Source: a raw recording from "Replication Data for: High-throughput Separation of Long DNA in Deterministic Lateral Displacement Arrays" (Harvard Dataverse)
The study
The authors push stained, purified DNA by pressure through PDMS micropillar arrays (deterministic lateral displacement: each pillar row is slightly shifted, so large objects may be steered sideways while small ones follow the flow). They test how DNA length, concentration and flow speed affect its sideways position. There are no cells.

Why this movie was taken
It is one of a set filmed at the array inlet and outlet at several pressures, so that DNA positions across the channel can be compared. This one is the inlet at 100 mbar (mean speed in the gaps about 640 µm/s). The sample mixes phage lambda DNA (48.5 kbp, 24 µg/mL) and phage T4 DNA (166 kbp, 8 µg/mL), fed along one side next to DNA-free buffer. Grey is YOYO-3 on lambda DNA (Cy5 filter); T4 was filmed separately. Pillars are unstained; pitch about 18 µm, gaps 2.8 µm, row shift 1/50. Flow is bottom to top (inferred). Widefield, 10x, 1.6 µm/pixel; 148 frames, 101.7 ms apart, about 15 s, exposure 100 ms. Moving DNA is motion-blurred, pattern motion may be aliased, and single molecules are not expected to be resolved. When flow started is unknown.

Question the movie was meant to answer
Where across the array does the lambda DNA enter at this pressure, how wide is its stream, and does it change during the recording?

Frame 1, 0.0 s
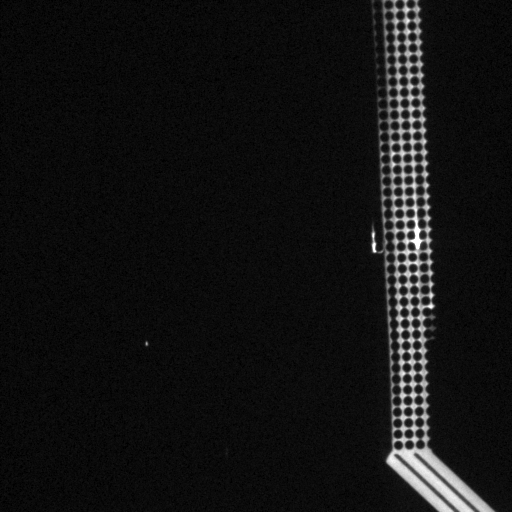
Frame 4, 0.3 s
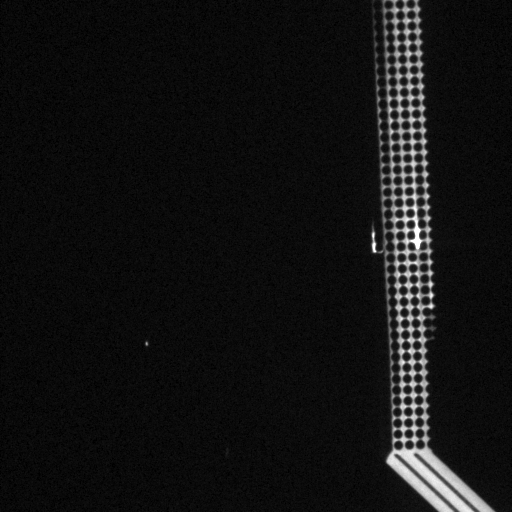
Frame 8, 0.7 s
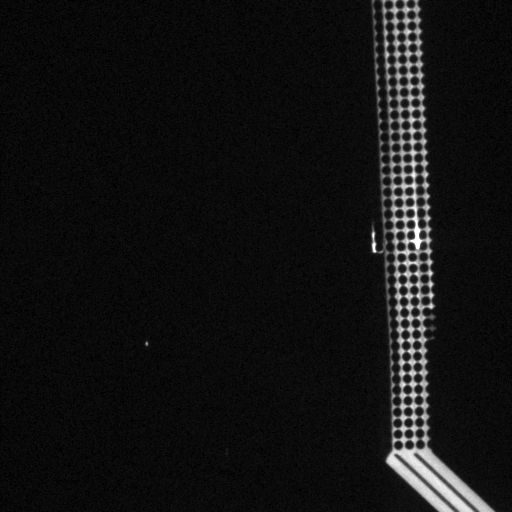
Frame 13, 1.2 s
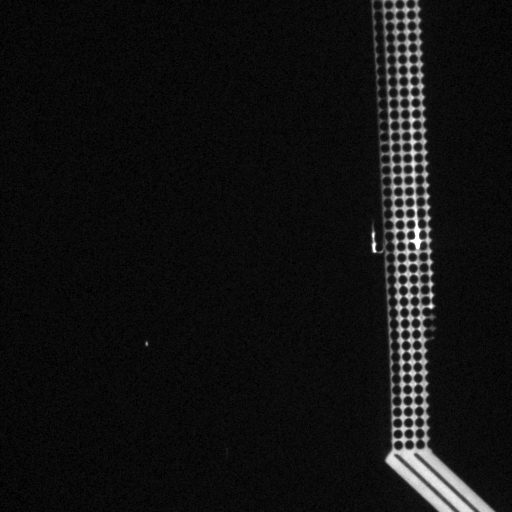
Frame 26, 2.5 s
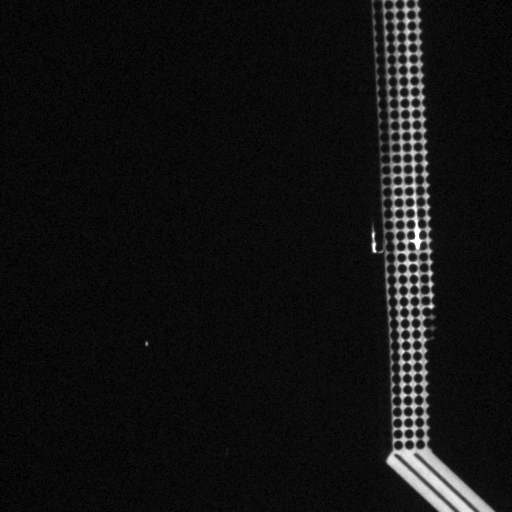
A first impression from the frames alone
DNA travels about twice as fast at the buffer edge as beside the wall. Seen: passing patches give about 430 µm/s in the outermost lane, about 300 and 260 µm/s in the next two, and about 210 µm/s near the wall. The gradient spans several columns, whereas in a dense pillar array wall drag usually decays over about one pitch (established knowledge). Inference: the crowded lambda and T4 solution is probably more viscous, so the array acts as a viscometer that maps DNA content to speed. If so, the stream's share of flow is smaller than its share of width, and the nominal speed does not describe the speed the DNA feels. Altered hydraulic resistance at the wall step or the inner tangle is an alternative.

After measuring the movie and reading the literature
DNA patches move faster at the buffer edge
In this pillar-filled channel, patches of DNA at the edge next to clean buffer drift up to about twice as fast as those deeper in the DNA stream, but the speed also changes up to twofold along a single lane, so thicker DNA solution is a possible cause and not a proven one.

What could not be done comes first. Separating DNA viscosity from geometry needs tracer beads with and without DNA, and no such movie exists here. Within-lane tests that could be run did not support viscosity.

Lambda DNA enters this array as a stream a few lanes wide beside clean buffer. I traced each lane and timed passing patches from row to row. The edge lane is the fastest in 6 of 7 windows along the 100 mbar movie, and the full order of the first four lanes holds in 5 of 7. At the top of the view the lanes run at about 500, 400, 310, 240 and, at the wall, 290 µm/s. Synthetic patches are recovered within about 2% and empty buffer lanes give no signal.

The exceptions matter. The wall lane is slower than its neighbour in only 2 of 4 windows, so simple wall drag does not fit. Near the inlet there is no orderly gradient. Speed also changes along a lane: the second rises from about 210 to 425 µm/s, falls to 250 and climbs to 410. Its peak is level with two stuck DNA tangles, which may push flow through the lanes between them; that is inference.

Across lanes, brighter means slower (rho -0.76). But brightness and position are almost the same variable here. Within a lane speed hardly follows brightness, and a lane does not significantly slow when it becomes brighter. From the paper's C/C* value a low-shear viscosity about twice that of water is plausible, but strong shear should reduce it.

At 1000 mbar the edge excess repeats only in the downstream half: 1.24-fold in lambda and 1.52-fold in T4, two channels of one condition. It is absent in the upstream half (0.96 and 1.09, intervals including 1). Whole-view long-separation timing did not show it clearly. The inner tangle is missing there, so that tangle is not required. The smaller size cannot be read as shear thinning, since coarser timing also distorts the 100 mbar gradient. At 3000 mbar speeds are unresolvable.

My best account is mixed: some viscous slowing, flow diversion by tangles and the wall step, and uncertainty over which streamline the patches mark. Depth averaging and lane blur could change the size of the effect. The paper's text uses one mean speed and gives no lateral profile. The nearest paper, from the same group, says DNA waves affect flow through higher local viscosity and calls for velocimetry. Local viscosity among pillars has been mapped with tracers. What remains new is a lane-by-lane patch-speed map, with the cause undecided.

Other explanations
(a) Viscosity as the main cause, about 28%. For: lane order, lambda trend, wall lane not slowest, repeat at 1000 mbar without the inner tangle. Against: no within-lane or time-resolved dependence; no orderly gradient near the inlet; lane 1 fluctuates twofold while intensity falls steadily.

(b) Tangles and wall step as the main cause, about 10%. For: lanes 0 and 1 peak level with the tangles; lane 3, holding the inner tangle, is the slowest at y 0-80. Against: lanes 0-3 are already ordered just upstream, y 255-335 (481/344/307/241); a weaker gradient persists at 1000 mbar without the inner tangle. The outer tangle is still present there, so this rival is not excluded.

(c) Patch speed reflects the streamline carrying contrast, not mean lane flow, about 9%. For: flank differences, curved tracks. Against: hard to give a consistent edge excess.

(d) Ordinary wall drag: disfavoured; the wall lane is not the slowest.

(e) Tracking, aliasing, projection, bleaching or drift as the source of the 100 mbar gradient: under 3%.

(f) Elastic DNA waves moving differently from the fluid: not excluded.

Shear thinning, the reader's prediction: not tested. The gradient looks weaker at 1000 mbar, but averaging the 100 mbar movie to similarly coarse timing also distorts it: edge/inner 351 against about 208 at 4x, 260 against about 190-196 at 6x, with lane 1 then fastest of the slow-lane values and the wall lane failing.

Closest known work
Nearest: PMC10603618 (passages opened). Same group; concentrated lambda DNA beside a second input stream in pillar arrays; says waves influence the flow 'by their higher local viscosity' and that particle velocimetry is still needed. Same idea; no lane speeds in the passages read. What is left as new is only a lane-by-lane patch-speed map of a DNA stream next to buffer, cause undecided.

PMC9611613 (opened): source paper; same movies; no lateral speed profile in the text read.

PMC10893274 (passages opened): DNA waves by array geometry, kymographs, u=Q/A; no lateral gradient in the passages read.

PMC7366636 (passages opened): maps local viscosity of xanthan among pillars by velocimetry and rheometry; same principle, but one uniform fluid with tracers.

PMC11506467 (passages opened): DLD boundaries disturb streamlines and velocity near walls; supports the geometry rival.

PMC12943604 (abstract opening only): relative viscosity from channel occupancy of two laminar streams.

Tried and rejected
Tracking bias at 100 mbar: rejected by synthetic and time-shuffled controls.
Averaging and projection: each lane is the mean of 3 px over the full depth, in widefield with 100 ms exposure. Motion blur is common to all lanes and is included in the synthetics, so it does not create the order. Depth projection, blur from neighbouring lanes, and averaging over fast and slow streamlines within a lane could alter its size, since patch speed is contrast-weighted and is not mean flow speed. The movie is a whole recording of consecutive frames, so excerpting is not involved.
DNA-free buffer lanes as a tracer: no coherent signal.
Brightness against speed over time: no significant relation. Within lanes along y: weak.
Fluctuation offset within the gap: no correlation, rho 0.16, at barely sufficient resolution.
3000 mbar: not resolvable.
1000 mbar: short separations give a steeper apparent gradient (lambda 2666 to about 1750-1800; T4 4255 to 1724 µm/s) but are biased high for fast speeds. A check alone suggested no clear repeat. The matched downstream-half test with calibration changed this to a weaker, downstream-only repeat.
'Weaker at high pressure means shear thinning': dropped, because coarse timing also distorts the 100 mbar gradient.
Stream width against pressure: lambda 35 px at the inlet at 100 mbar, 45-46 px at 1000 and 3000 mbar; not used, because feed conditions and clogging differ.

